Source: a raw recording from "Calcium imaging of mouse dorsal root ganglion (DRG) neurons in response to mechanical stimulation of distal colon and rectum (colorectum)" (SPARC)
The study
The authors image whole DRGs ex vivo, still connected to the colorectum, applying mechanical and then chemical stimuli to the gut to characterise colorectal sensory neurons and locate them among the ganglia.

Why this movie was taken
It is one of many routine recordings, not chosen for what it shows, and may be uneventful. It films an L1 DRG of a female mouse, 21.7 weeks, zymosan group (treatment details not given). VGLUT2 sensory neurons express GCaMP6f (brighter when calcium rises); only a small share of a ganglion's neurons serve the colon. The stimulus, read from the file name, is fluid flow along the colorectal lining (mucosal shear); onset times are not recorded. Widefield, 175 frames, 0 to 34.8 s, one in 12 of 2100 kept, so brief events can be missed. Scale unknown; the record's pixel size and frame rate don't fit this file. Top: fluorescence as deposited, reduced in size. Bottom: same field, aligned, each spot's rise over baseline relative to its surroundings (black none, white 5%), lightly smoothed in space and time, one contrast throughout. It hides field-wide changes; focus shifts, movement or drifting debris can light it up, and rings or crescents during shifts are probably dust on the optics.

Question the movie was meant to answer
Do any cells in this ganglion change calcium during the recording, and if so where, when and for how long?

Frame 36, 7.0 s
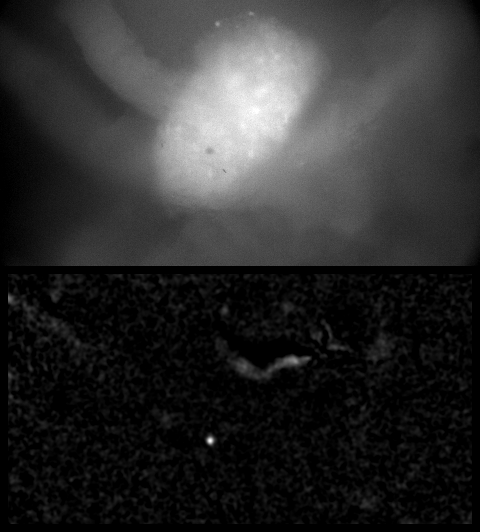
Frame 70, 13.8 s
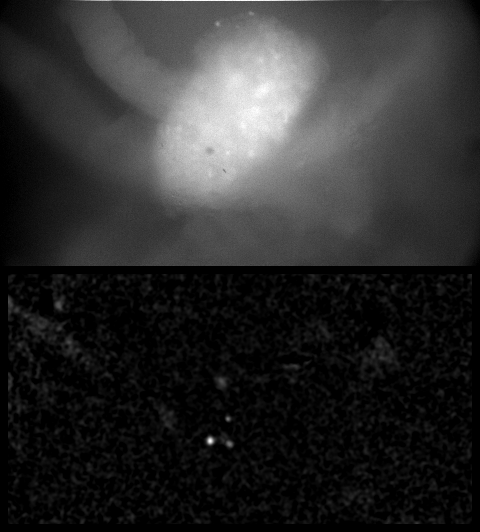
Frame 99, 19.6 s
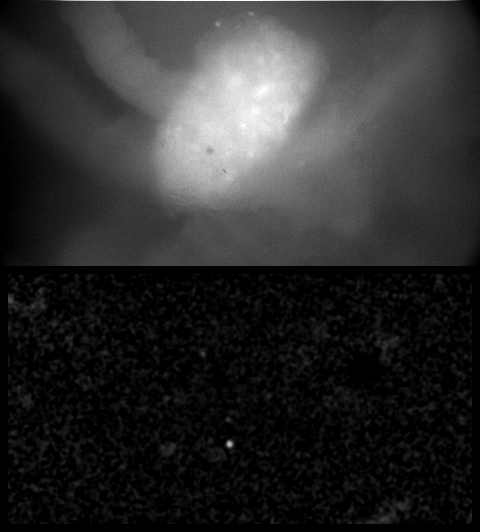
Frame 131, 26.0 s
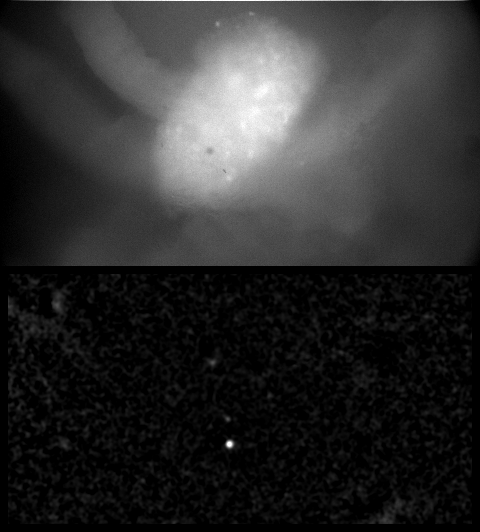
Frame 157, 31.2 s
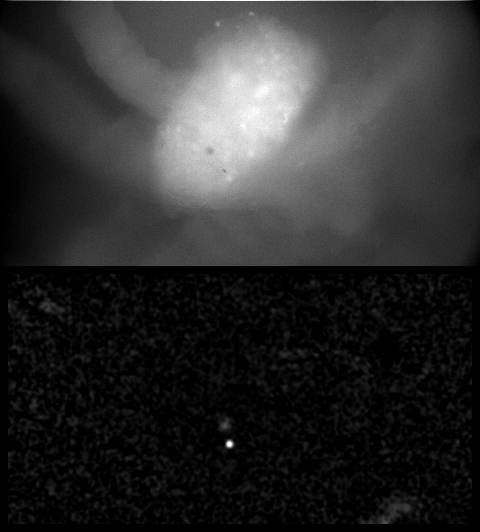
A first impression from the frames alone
Two somata's calcium may follow the strength of the tissue pulses with a lag of a few seconds. Seen: in the kymograph the trunk pulses are strongest near 9 and 11.2 s, weak near 15-18.3 s, and stronger again near 20, 22 and 24.9 s. The central soma rises near 8.6 s, again from 12 s (peak about 14.6 s), reaches a trough near 18.8 s, peaks near 22.4 s and is at baseline by about 28 s. The second neuron rises from 12 s, sags to 18.8 s and recovers from 19.4 s. Neither follows single pulses, but both roughly follow their slow envelope. Inference: if pulse size reflects wall deformation, these cells could be integrating mechanical drive, and this would explain their shared trough without coupling between them. Against it: the second neuron stays high after the rocking stops, both cells were also active in a distension recording without rocking, and three episodes are few.

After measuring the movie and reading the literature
Two nerve cells show no pulse-strength tracking
Two nerve cells in a mouse sensory ganglion brightened and dipped slowly while fluid ran through the attached gut, but in this single recording their signals could not be shown to follow how strongly the tissue was rocked.

The needed repeats could not be run: neither cell is active in the other shear recording, there is no valve log, and no unstimulated recording was available. The cause of these signals is therefore untested.

When fluid runs through the attached colorectum, the L1 ganglion rocks from about 5.6 to 27 s. The first reader suggested that two neurons track the strength of that rocking a few seconds late. Both cells are real. The central soma rises to about 14 s, dips at 18.6, peaks at 22.6 and is back by 28 s. The second climbs from about 11.6 s, sags slightly to 18.4 s, then rises and holds. None of 33 inactive bright somata shows comparable steps, and the result holds in unaligned raw frames, so averaging, alignment or the relative-brightness panel did not create it. The kymograph, which shows only rises, did exaggerate the pulse contrast.

The link to pulse strength was not found in either cell (0 of 2), in any of 10 active cells here, or in 9 sites of the second shear run, when both controls must be passed. The central soma is at a trough amid the strongest rocking and falls through the 25 s pulse. Shuffled pulse sizes fit a leaky integrator as well as the true ones (p 0.80 and 0.62). Artificial 4% followers added to real slow traces were detected in 61-75 of 93 trials depending on window and control, so a strong relation should usually show, but a weak one could hide.

Some results lean the other way. Two coarse envelopes gave low p for the central soma over the whole movie, not during flow. The second neuron's integrator fit exceeded all 31 control traces, though only through timing. A different cell, H, lags by 3.0-3.4 s with circular p 0.04-0.07, and its site gives 0.07 in the second run, but neither stands out from unrelated cells (0.10-0.32).

What remains looks ordinary. Low-rate firing sums into slow calcium in this preparation (PMC6513768). Other cells are bright before flow or rise after it, and both neurons are active in distension. Slow flow response and spontaneous firing cannot be separated. The two cells' rates of change agree closely (r 0.56-0.72, above 62 of 62 cross-movie pairings), but this was noticed afterwards, rests on two rises and is absent in distension.

The paper treats rocking as an artefact and, in the parts read, reports no pulse-strength relation. Same-plane repeats with valve timing would settle flow dependence.

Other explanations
1. Integration of pulse strength in B and C: about 10%. For: both dip near 18.5 s after the weak 15-18 s pulses. Against: 0 of 2 cells pass.
2. Slow, long-latency response to flow being on, not graded by pulse: about 35%, part of the best explanation. Against: no onset log, no repeat of these cells.
3. Ongoing or spontaneous firing, perhaps zymosan-related: about 40%, part of the best explanation. For: cells active before flow and in distension. Against: no unstimulated control.
4. Motion, focus or dust artefact: about 5%. 0 of 33 inactive bright somata show the steps. Two of three points around the cells stay within 0.2%; the midpoint falls 0.9% at 11-14 s, opposite in sign, and its reference ring approaches both cells. Axial shift was not measured separately.
5. None of these: about 10%.
Not exclusive with 1-3: shared input or coupling of B and C. Their rates of change agree at r 0.56-0.72, above all 62 cross-movie pairings and highest of 45 pairs here. Against: chosen after looking, two shared rises, -0.24 at 5.6-11 s, 0.07 at 24-34 s, -0.02 in distension, where an unrelated pair reaches 0.51.

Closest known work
Nearest: PMC6513768 (opened), same lab, lumbosacral ganglia, same shear stimulus. Signals return to baseline 1-2 s after a spike and sum above 0.5 Hz, so slow plateaus from low-rate firing are expected. No comparison of calcium with pulse size in the parts read. Nothing is left as new here, since the proposed relation failed.
PMC7991386 (opened): same preparation; baseline rises during stimulation above 0.5 Hz; no comparison with pulse size in the parts read.
PMC11017743 (opened): spontaneous DRG calcium activity in inflamed mice, silenced by lidocaine on the nerve; supports rival 3; differs in being in vivo, L4, GCaMP6s.
PMC9916822 and PMC4602093 (search openings only): neuron-glia coupling in DRG, relevant only to shared input.
PMC5017920: not available.

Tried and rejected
Four smoothed motion envelopes: nominal whole-movie hits for C with two, and for H with some, explained by the on-off shape of flow for C (gone during flow); H remains a near miss. Leaky-integrator fits: B's r=0.79 sits at the grid edge and shuffled sizes do as well. Glow between B and C: no shared rise between them. Frame sampling: one frame in 12 is kept, but rocking in this run is mostly 0.5-0.6 Hz, with 4% of trunk power above 1.5 Hz, so aliasing is unlikely; the second run rocks near 1.4 Hz and its pulse sizes are coarsely sampled. First registration attempt failed on a software argument.

